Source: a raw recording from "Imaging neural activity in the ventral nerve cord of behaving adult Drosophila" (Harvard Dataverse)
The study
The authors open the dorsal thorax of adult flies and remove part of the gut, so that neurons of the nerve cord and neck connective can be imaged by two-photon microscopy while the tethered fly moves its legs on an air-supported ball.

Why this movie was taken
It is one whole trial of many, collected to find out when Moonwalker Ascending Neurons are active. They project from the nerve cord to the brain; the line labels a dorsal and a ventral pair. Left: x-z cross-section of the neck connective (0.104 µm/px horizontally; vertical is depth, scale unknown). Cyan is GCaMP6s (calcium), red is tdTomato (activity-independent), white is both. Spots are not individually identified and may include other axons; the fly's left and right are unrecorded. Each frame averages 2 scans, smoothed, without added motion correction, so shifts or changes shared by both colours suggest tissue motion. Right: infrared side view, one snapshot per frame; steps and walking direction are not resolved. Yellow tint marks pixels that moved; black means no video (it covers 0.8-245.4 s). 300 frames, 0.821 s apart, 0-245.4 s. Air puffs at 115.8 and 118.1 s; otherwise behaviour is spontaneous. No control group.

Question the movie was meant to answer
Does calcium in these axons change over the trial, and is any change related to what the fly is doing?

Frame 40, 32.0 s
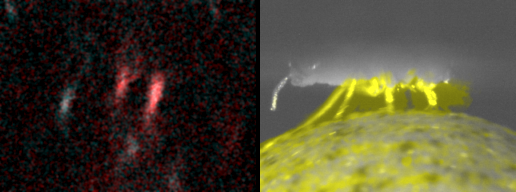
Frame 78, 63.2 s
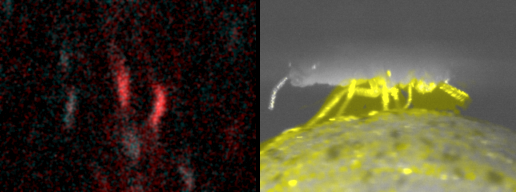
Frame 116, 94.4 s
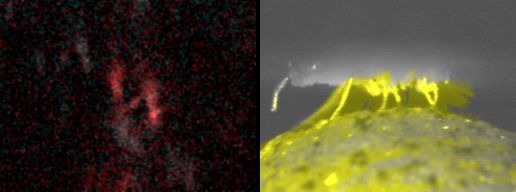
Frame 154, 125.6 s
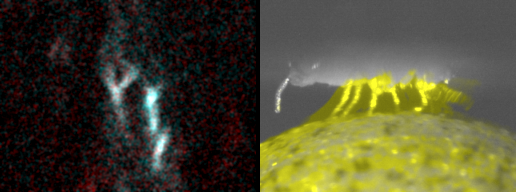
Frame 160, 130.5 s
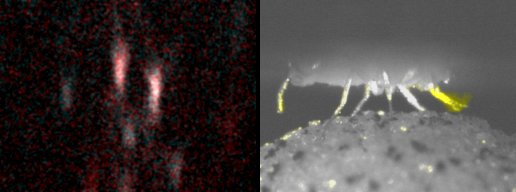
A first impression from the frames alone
The hanging body-end structure moves at burst times and can move when the legs are almost still. Seen: the structure is strongly motion-tinted at 6.6, 125.6, 160.9, 188.8, 209.3-210.1 and 245.4 s, when calcium is raised, but much less so at 32.0, 63.2 and 91.1 s, when the legs move vigorously and calcium is low. It is also tinted at 130.5 and 213.4 s, when the legs and ball are nearly still and calcium is slightly above rest. There are exceptions: it moves at 151.8 and 216.7 s with low calcium. The notes give a correlation of about 0.5, higher than for legs or ball. Inference: the axons may follow a postural, abdominal or proboscis effort that legs alone do not reveal.

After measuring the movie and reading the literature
Hanging thread jolts when the neurons switch on
In one fly, a thread hanging from the rear end swung inward more than usual each time certain neurons running from nerve cord to brain switched on, but the whole body also shifted slightly at those moments, so the thread probably just shows the fly rocking as its legs push the ball.

Dorsal moonwalker ascending neurons carry signals from nerve cord to brain, and the source paper reports that they fire when a tethered fly extends all six legs and pushes down on its ball. The first reader saw a thin structure at one end of the body moving at these times, better timed than the legs, and suggested a hidden postural or abdominal effort.

The tests against that idea come first. If the abdomen moves by itself, its shift should exceed the head's. Over 41 calcium onsets in four movies of two flies, the abdomen surface steps forward more than usual in 35, but the head does so in 33. After subtracting the head, 25 of 41 remain above the moving-control median and no movie exceeds leg starts. In this fly's second trial, ordinary leg starts without calcium moved the thread almost as much (3.4 px at 31 starts vs 4.6 px at 5 onsets, p=0.21). The quiet-leg effect also failed there.

What remains is the main-movie observation. Thread motion correlates with the calcium ratio (0.47), legs and ball do not. At 8 of 8 onsets the tip stepped inward more than the control median, 5.0 px against 1.1 px when moving and 2.0 px at leg starts (p=0.0016). Yet 125.6 s, a listed burst, shows little motion, because calcium lingers while movement marks onsets, and 5 of 18 large swings had no calcium rise.

The structure hangs at the rear, is absent in fly 4, and its tip and base move together, so I take it as inert debris or extruded material; this is inferred. It follows the abdomen more than the head (0.70 and 0.46 vs 0.20 and 0.08), and abdomen or thread adds to prediction of calcium beyond leg and ball images in four movies. These keep an abdominal part possible. But the animal sits in a thin steel sheet, the body shift is a fraction of a pixel, and one snapshot per 0.8 s cannot score pushing, so 'beyond the legs' means beyond what these images show.

Excluding tinted pixels leaves the abdomen result unchanged, so the display did not make it; the head patch is noisier. The nearest paper I opened, the source itself, already gives pushing as the correlate, and a later screen agrees. Best reading: the thread is an accidental pointer showing the body rocking during pushing. The cause is untested; full-rate video from all five flies with pushing scored would test it.

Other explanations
1. Active abdominal contraction beyond the push. For: correlations and predictions listed above. Against: disappears at onsets when head shift is subtracted (25 of 41, chance about 20). 12%.
2. Generic leg starting, with no special tie to calcium. For: 1625, thread p=0.21 and abdomen p=0.33 vs leg starts. Against: main movie thread p=0.0016; abdomen beats leg starts in the main and both fly-4 movies. 15%.
3. Air puffs or the ball's air stream. For: puffs in 1625 at 28.7, 29.9 and 33.6 s moved the tip 6.1, 6.7 and 3.4 px with no calcium rise, though the fly may also have reacted. Against: most onsets have no puff. 6%.
4. Imaging or display artefact: ratio from tissue motion, tint altering pixels. Against: two-colour ratio rises several-fold with second-scale decay; abdomen result is unchanged when tinted pixels are excluded (97-99% of pixels kept). Head patch keeps only 57-73% and has gaps in 3 movies seen, so head values are less sure. Under 5%.
5. Proboscis effort: wrong end. Under 2%.

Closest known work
PMC6197219 (opened, passages): the nearest; same flies and neurons, dMAN events with six-leg push-down. Left as new: only that a rear-end thread and the body surface shift at these onsets, which pushing would be expected to cause.
PMC10076225 (opened, passages): MANs encode pushing and backward walking, more weakly forward walking; abdomen was tracked, but no passage found relating it to MANs.
PMC9605690 and PMC9411199 (opened, passages): nothing on MANs and abdomen found.
PMC5702315 (not opened, abstract only): adult ventral abdominal muscles.

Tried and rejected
Abdomen-specific movement at onsets: failed after subtracting head shift. Generality across this fly's trials: failed the leg-start control in 1625. Upward shift in 1629 and 1625 not above leg starts (p=0.29, 0.19). Reverse test: 47 of 360 no-calcium windows (12/89, 20/129, 10/58, 5/84) show a forward abdomen step at least as large as the median onset step. Raw tint of the abdominal end failed in fly 4 (partial r -0.03, -0.10) because hindlegs enter the region. Head dx correlation with onset in 1625 and 1629 was null (0.02, 0.07), although the untinted-pixel step test found head movement. Leg tint did correlate with calcium in one fly-4 movie (0.39). Maxima over short windows favour positive steps; controls used the same measure. Snapshots, not averages, supply positions; tint sums motion within a frame. Reflected leg light was fitted as gain and offset, not fully excluded.

